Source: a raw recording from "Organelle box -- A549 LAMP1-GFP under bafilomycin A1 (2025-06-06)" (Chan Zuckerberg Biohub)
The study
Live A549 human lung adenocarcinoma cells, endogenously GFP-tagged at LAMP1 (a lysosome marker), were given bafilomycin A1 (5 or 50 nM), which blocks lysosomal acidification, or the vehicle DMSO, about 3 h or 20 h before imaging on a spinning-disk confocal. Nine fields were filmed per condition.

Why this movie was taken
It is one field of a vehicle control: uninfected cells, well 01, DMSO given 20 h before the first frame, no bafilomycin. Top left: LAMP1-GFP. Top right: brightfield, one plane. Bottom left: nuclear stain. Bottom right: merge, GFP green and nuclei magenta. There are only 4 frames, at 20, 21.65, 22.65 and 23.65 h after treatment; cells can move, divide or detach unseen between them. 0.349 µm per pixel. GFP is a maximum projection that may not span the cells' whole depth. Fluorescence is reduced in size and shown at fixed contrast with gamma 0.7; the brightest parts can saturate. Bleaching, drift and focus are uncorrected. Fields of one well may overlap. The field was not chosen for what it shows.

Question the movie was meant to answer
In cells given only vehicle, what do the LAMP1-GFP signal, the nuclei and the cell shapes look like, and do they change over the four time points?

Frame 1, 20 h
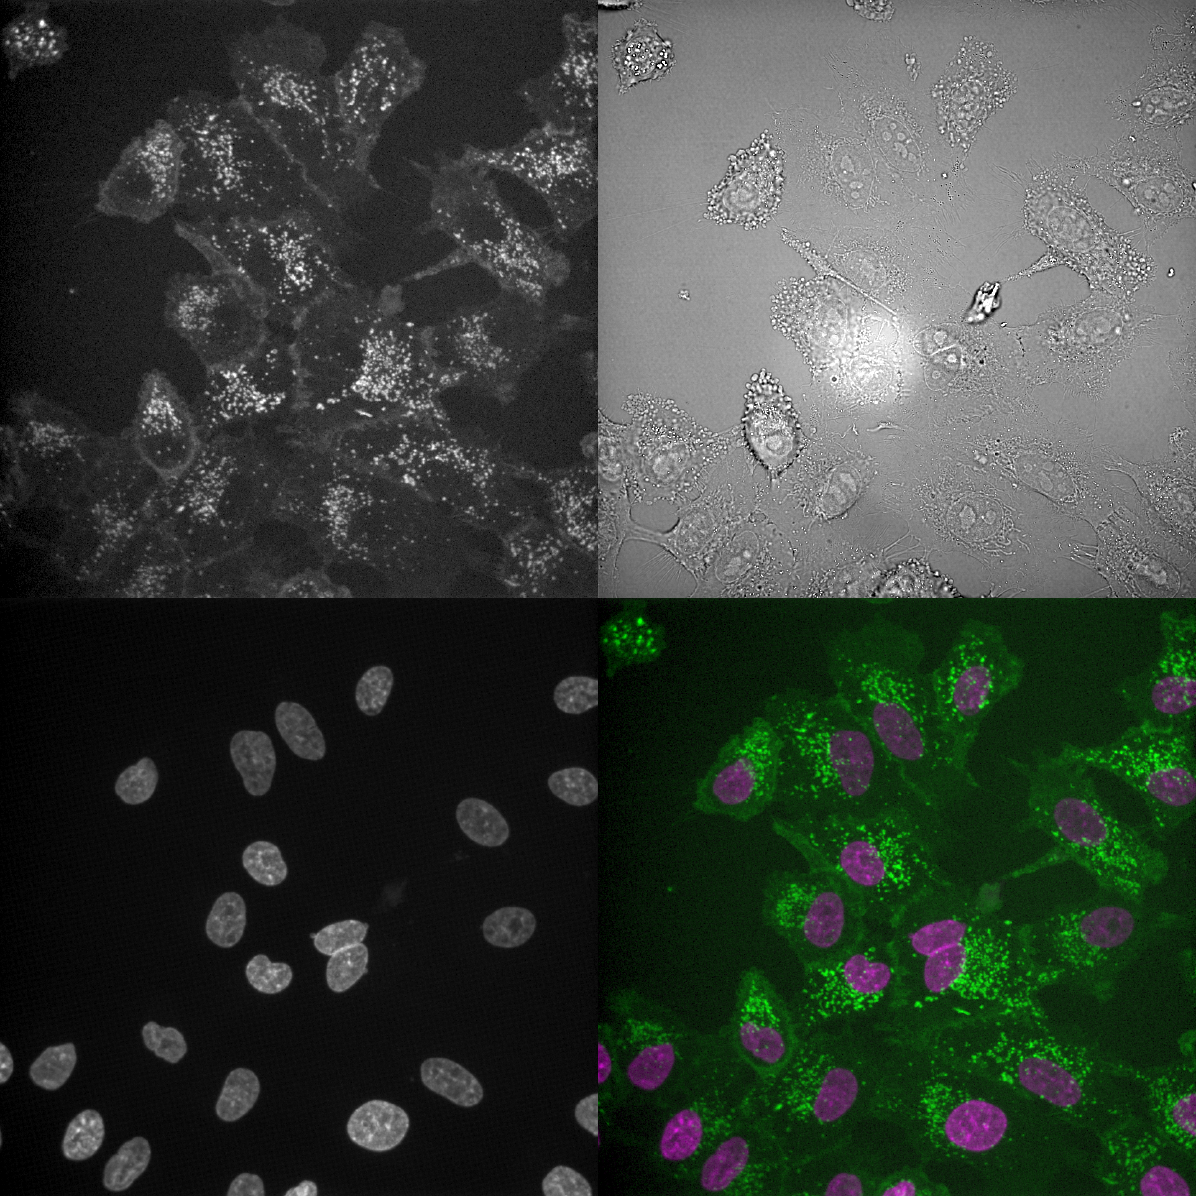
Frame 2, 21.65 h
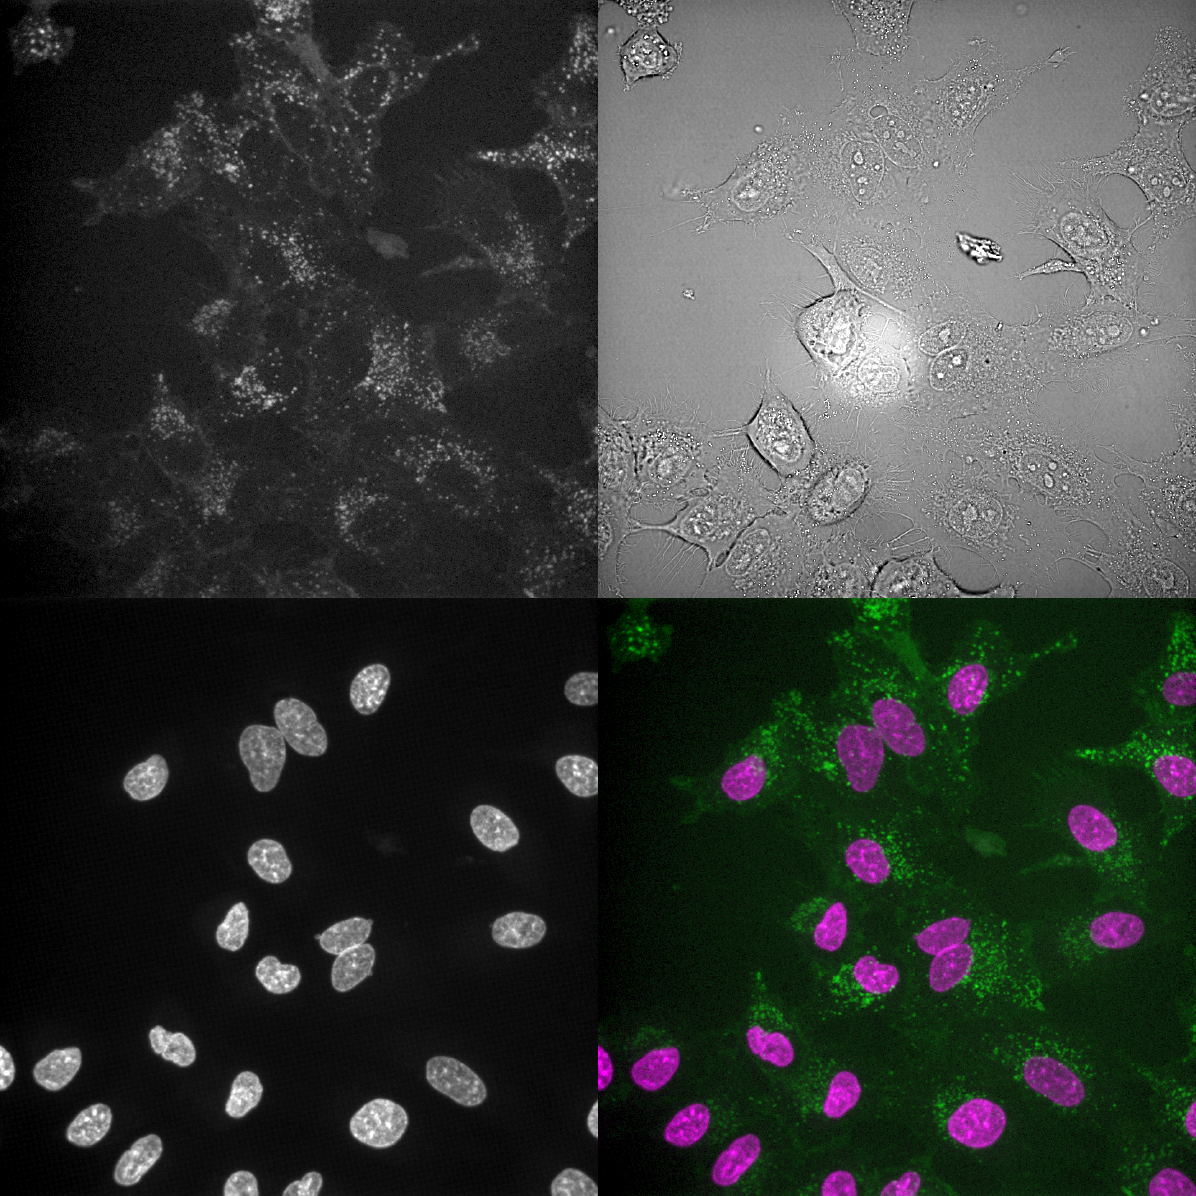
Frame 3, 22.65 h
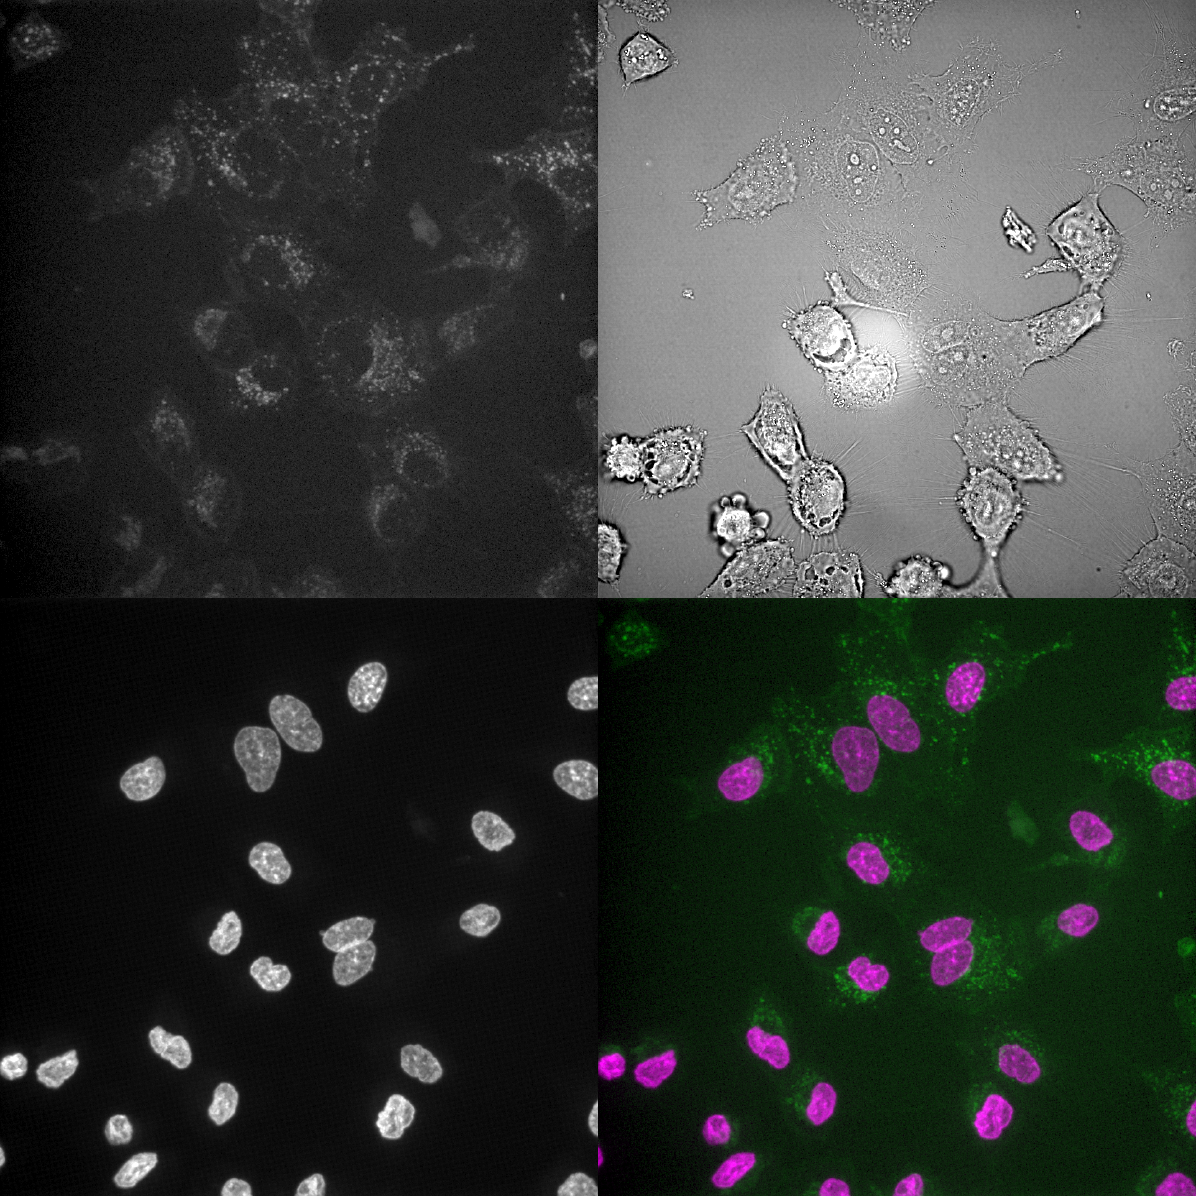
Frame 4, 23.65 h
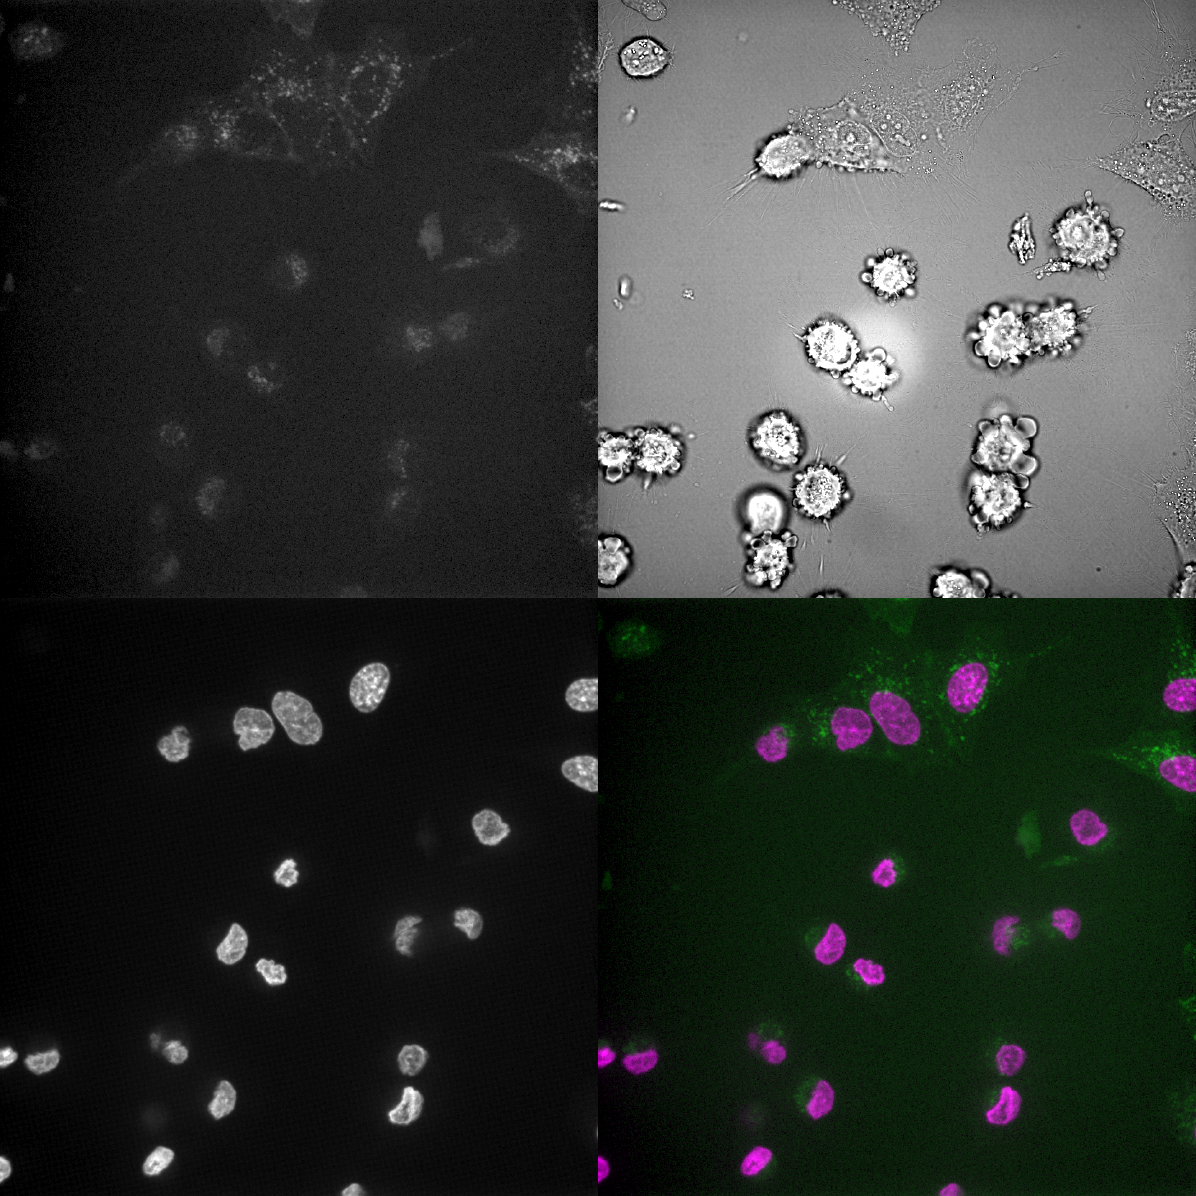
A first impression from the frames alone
Vehicle-treated cells retract, round and bleb within two hours of filming. Seen: mostly spread cells at 20 h draw in by 21.65 h, contract with retraction fibres at 22.65 h, and most are round and heavily blebbed at 23.65 h, with no mitotic figures. Context from the notes: one other field of this well rounds, while other vehicle fields and a 50 nM bafilomycin field stay mostly spread, so DMSO alone does not explain it. Established: blebbing with loss of adhesion points to actomyosin pressure exceeding cortical and substrate attachment. Inference: a local stress such as light plus DNA dye, medium or temperature, or early death. A control that collapses can be mistaken for a drug effect.

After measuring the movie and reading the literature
Untreated control cells collapse during filming
In two of four filmed spots of a drug-free control well, most lung cancer cells rounded up and bubbled at the surface within about three and a half hours, a local stress of unproven cause, so those late control images cannot be taken as healthy.

The tests that would settle the cause cannot be run here: no unlit or dye-free field, dose record or death marker exists. A proxy test came out against accumulated light dose as sufficient. At matched GFP loss, 14 of 24 near-full-size nuclei in collapsing fields shrank by the next frame, but 1 of 74 in spread fields. The collapse is confirmed; its cause is not.

A549 cells given only DMSO should stay flat during filming. In this field most do not. They retract by 21.65 h, contract at 22.65 h and are round and blebbed at 23.65 h, while a group at the top and right edge largely survives. Of 15 tracked nuclei, 13 end below 0.65 of their starting area. They wrinkle without mitotic figures or clear fragmentation. Projection or focus may bias nuclear size, but not the fibres and blebs in single-plane brightfield; drift is small.

The collapse is local. Field 000001 of the same well repeats it, 13 of 18 nuclei. Two further fields of that well begin only late and in part, 0 of 18 and 1 of 16. A 3 h vehicle field and a 50 nM bafilomycin field have 0 of 23 and 0 of 29. This is one affected well, not several replicates. DMSO alone is an unlikely cause.

In the collapsing fields GFP fades faster and nuclear stain rises earlier, even in nuclei whose area has not changed: 8 of 13 such nuclei later collapse, against 1 of 67 elsewhere. Retraction is already visible then, so this is not shown to precede it. In 000001, GFP loss is graded and separates later fates. In the main field it does neither by the per-cell tests. Stain level alone does not suffice either: 14 of 20 against 0 of 56 at matched levels.

Uneven filming damage, or filming damage on locally sensitised cells, remains my first choice at about 45%. Local medium, dye-delivery or temperature stress is close behind at 35%. Blebbing by actomyosin pressure is established knowledge but untested here; death is inferred.

The record reports none of this. Detachment and death after imaging light are known, closest in PMC4611486. PMC12738901 warns that media or temperature can give similar patterns, and PMC11567556 lists blebbing as a sign of phototoxicity. What is left is a quality warning for late frames of two fields in this vehicle well, not new biology.

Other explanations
1. Local medium, dye-delivery, temperature or other stress in part of well 01, independent of light: about 35%. For: patchy within one well; matched stain and matched GFP loss are both harmless in the other fields. Against: nothing direct; no measure of medium or temperature exists.
2. Nuclear-dye load alone: about 7%. For: in 000001 frame-2 stain was higher in cells that shrank (0.46 against 0.32, p 0.003), and in both collapsing fields higher stain went with smaller frame-2 nuclei (rho -0.62, -0.47), part of which is concentration by shrinkage. Against: at matched stain (0.36-0.56), 14 of 20 intact nuclei at frame 2 in collapsing fields shrank next hour, 0 of 2 at frame 3, and 0 of 56 observations in spread fields. In main, stain did not differ by fate (p 0.57, only 2 survivors).
3. Spontaneous death or DMSO toxicity: about 8%. Against: other fields of the same well stay mostly spread.
4. Display, drift, projection or focus artefact: about 2%.
5. Mitotic rounding: about 1%; no mitotic figures.
Remaining about 2%: other.
The stain rise may be slow loading, lost efflux or greater permeability; not separable.

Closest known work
Nearest: PMC4611486 (passages opened): illuminated cell lines later detach and die or freeze; 405 nm is especially harmful. Same: loss of attachment after imaging light. Differs: controlled, high irradiance, 20-24 h follow-up; passages read do not concern A549 or a LAMP1 reporter. Left as new: only that this happened in two fields of this vehicle well, with light unproven.
PMC12738901 (passages opened): dose- and wavelength-dependent light stress, stress rounding separated from mitotic rounding, near-UV worst; CHO and HeLa, mitotic timing. It also warns that temperature, media or cumulative damage can give similar patterns.
PMC11567556 (passages opened): lists membrane blebbing as a sign of phototoxicity; intestinal organoids.
PMC11468280 (passages opened): Hoechst used at nanomolar dose with a 4x objective; phototoxicity not excluded with high-resolution objectives.
PMC3599614 (passages opened): neurons imaged with Hoechst viable at least 6 h; speaks against obligatory dye toxicity.
PMC8718804 and PMC10620154: search results only, not opened.

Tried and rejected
Nuclear stain level as sole cause: failed the matched-level test.
GFP loss, as a light-dose proxy, as sufficient cause: failed the matched-loss test, 14 of 24 against 1 of 74.
Double exposure through overlap of opened fields: the first overlap test failed its planted control; the repeat recovered planted 10-25% overlaps exactly in both channels, and real pairs gave only a zero-shift fixed-pattern peak. This does not exclude overlap below 10% or with unopened fields.
Per-cell linear gradient of GFP loss in main: not found (p 0.88).
Apparent vertical exposure edge at the right of 000001 (1.02-1.04): 0.93 with local background; not claimed.
Brightfield roughness as rounding score: rejected, it checks of 31 spread bafilomycin cells rounded.
First-frame stain or first-frame GFP as predictor: stain did not differ by fate in either field (p 0.48, 0.72); GFP did in 000001 only (p 0.035). Many comparisons were made; isolated p values of 0.02-0.05 are not relied on.

